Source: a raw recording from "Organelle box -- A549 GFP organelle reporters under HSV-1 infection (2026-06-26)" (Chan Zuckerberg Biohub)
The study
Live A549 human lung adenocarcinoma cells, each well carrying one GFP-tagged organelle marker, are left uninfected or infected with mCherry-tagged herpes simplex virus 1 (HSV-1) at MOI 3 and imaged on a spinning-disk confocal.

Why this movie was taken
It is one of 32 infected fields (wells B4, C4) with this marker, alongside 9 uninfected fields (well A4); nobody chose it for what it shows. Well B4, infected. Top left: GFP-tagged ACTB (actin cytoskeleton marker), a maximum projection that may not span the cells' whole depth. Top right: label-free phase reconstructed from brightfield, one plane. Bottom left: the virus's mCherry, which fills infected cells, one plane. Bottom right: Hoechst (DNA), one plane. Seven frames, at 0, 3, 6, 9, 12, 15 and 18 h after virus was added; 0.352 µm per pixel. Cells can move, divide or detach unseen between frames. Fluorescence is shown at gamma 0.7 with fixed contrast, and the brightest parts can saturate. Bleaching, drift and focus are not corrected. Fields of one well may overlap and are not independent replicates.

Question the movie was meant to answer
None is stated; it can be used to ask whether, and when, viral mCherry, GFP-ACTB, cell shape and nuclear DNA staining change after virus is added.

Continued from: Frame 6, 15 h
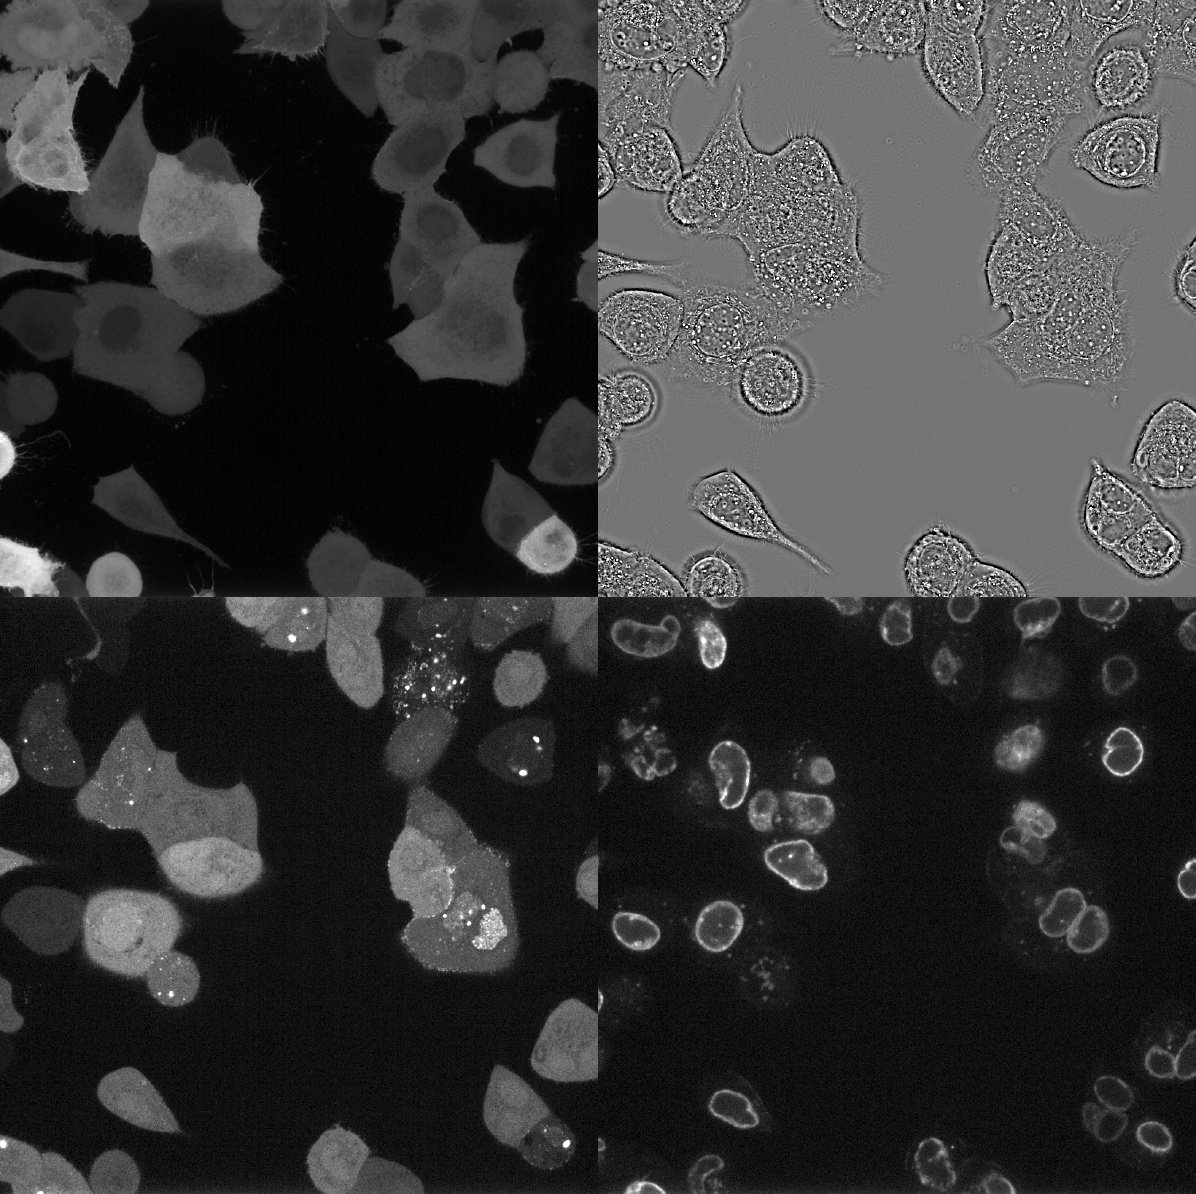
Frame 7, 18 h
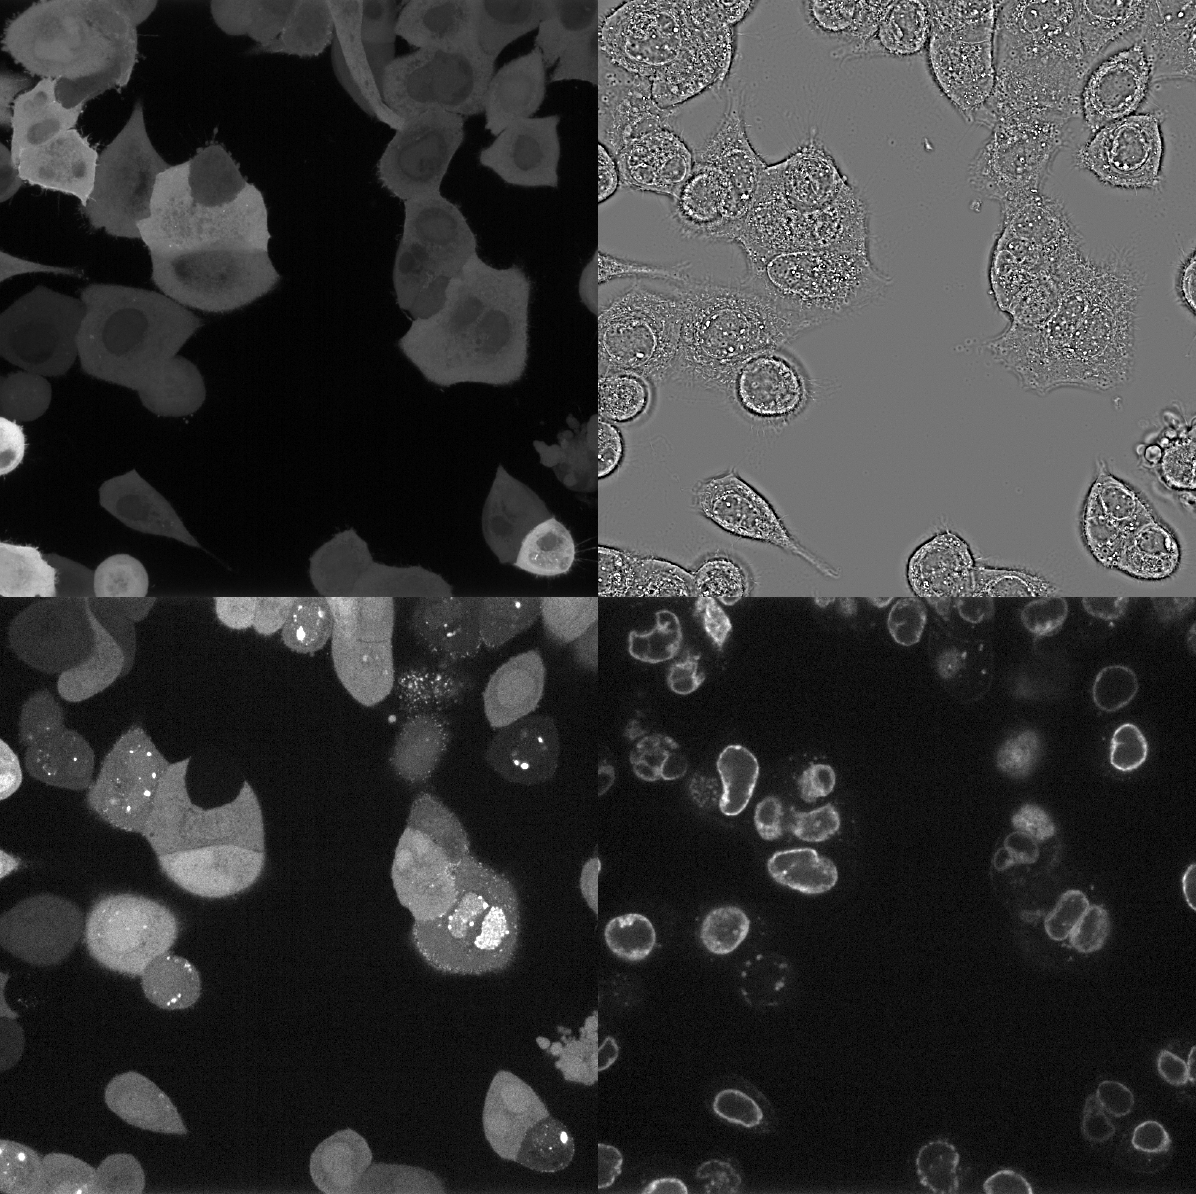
Late infection is now diverging: one cell is breaking down while most others stay attached and some keep spreading. The cell at the lower right edge, smooth at 15 h, has collapsed into a ragged, blebbing mass. GFP-ACTB and mCherry there are about as bright as at 15 h, so it has not leaked all its contents. Nuclei there keep Hoechst rims rather than condensing, so the death pathway stays unresolved.

In the large right-hand cell, both nuclei now carry bright granular mCherry patches inside their chromatin rims. The second nucleus repeating the first suggests progressive nuclear recruitment, probably to viral replication or assembly sites. GFP-ACTB is now more clearly excluded from these and several other nuclei. Both nuclei are about as wide as at 15 h (just over 300 µm²), so this may come from the cell thinning over already enlarged nuclei rather than from new swelling.

The upper-right sphere has respread, and its nuclear ring is wider (about 190 to 245 µm²). The shrunken mCherry-negative cell atop the left-hand cluster has also enlarged, and its nucleus has opened from about 93 to 151 µm² around a dark interior, so my earlier suggestion of death looks wrong. Whether it is infected without visible reporter cannot be told.

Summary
HSV-1 delivers its genome to the nucleus, expresses its genes there and is known to build replication compartments that displace host chromatin. These A549 cells began as flat islands without detectable mCherry (0 h). Some began to round by 3 h, and most contracted between 3 and 6 h, when cell cover fell from 61% to 41%, leaving spheres, spindles and retraction fibres. mCherry was faint in one cell at 3 h, clear in a minority at 6 h, in most cells at 9 h, and brighter afterwards. One cell entered mitosis by 3 h and probably divided by 6 h. By 9 h many nuclei were Hoechst rims around dark interiors, probably marginated chromatin, and several swelled by 12 h. From 9 to 15 h many cells respread and rebuilt contacts as mCherry rose, so infected cells could still use actin to spread and adhere, though others rounded up. mCherry also gathered in puncta from 9 h and in granular patches inside nuclei from 12 h, brightening to 18 h. One cell at the lower right edge had collapsed into blebs at 18 h; most others stayed attached.

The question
Largely answered for timing, partly for cause. mCherry: first haze in one cell at 3 h, about 4 of 25 measurable nuclei positive at 6 h, 20 of 27 at 9 h, nearly all by 12–18 h; none in two uninfected fields. Hoechst: textured nuclei at 0 h, suggestive rims at 6 h, strong rims in about a quarter of nuclei at 9 h and around 40% at 12–18 h, against none in the uninfected fields, although single planes and focus affect individual nuclei. Shape: contraction begins by 3 h, is strongest at 3–6 h and partly reverses at 9–15 h. Two other infected fields, one in another well, contract by 6 h too, while two uninfected fields spread from 42% to 82–94% cover and keep dividing. Contraction thus goes with exposure to virus or inoculum, but precedes visible mCherry in most cells, so its trigger is unknown. GFP-ACTB mainly follows cell shape; no specific actin rearrangement is established. Few fields, one uninfected well, and 3 h gaps limit the claim.

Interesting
1. Two adjacent nuclei, apparently sharing one large right-hand cell, gain granular mCherry patches unequally: one patch and a few dots at 12 h, one strong and one faint patch at 15 h, both strong at 18 h. Nuclei in shared cytoplasm may progress separately, perhaps through different viral genome numbers. Fairly confident in the pattern and nuclear location, low in the cause. Test with a membrane marker, ICP8 and capsid staining, and genome FISH.

2. Some cells keep a few large mCherry puncta with weak diffuse signal (the right-hand cell with the rimmed nucleus, 9–18 h, where they lie inside the nucleus along the chromatin rim), while others fill evenly. This could reflect a different infection stage, reporter aggregation or a stalled infection. Pattern fairly sure, meaning unsure. Test with z-stacks, staining for early and late viral proteins, and single-cell virus yield.

3. Cells contract before visible mCherry, then respread as it rises; uninfected fields do not contract. One cell atop the left-hand cluster enlarges while still mCherry-negative at 18 h. An entry response, early viral proteins or a component of the inoculum could trigger contraction. Moderate confidence in a link to the virus or inoculum, low in the mechanism. Compare mock inoculum, UV-inactivated virus and Rho-kinase inhibition at shorter intervals.

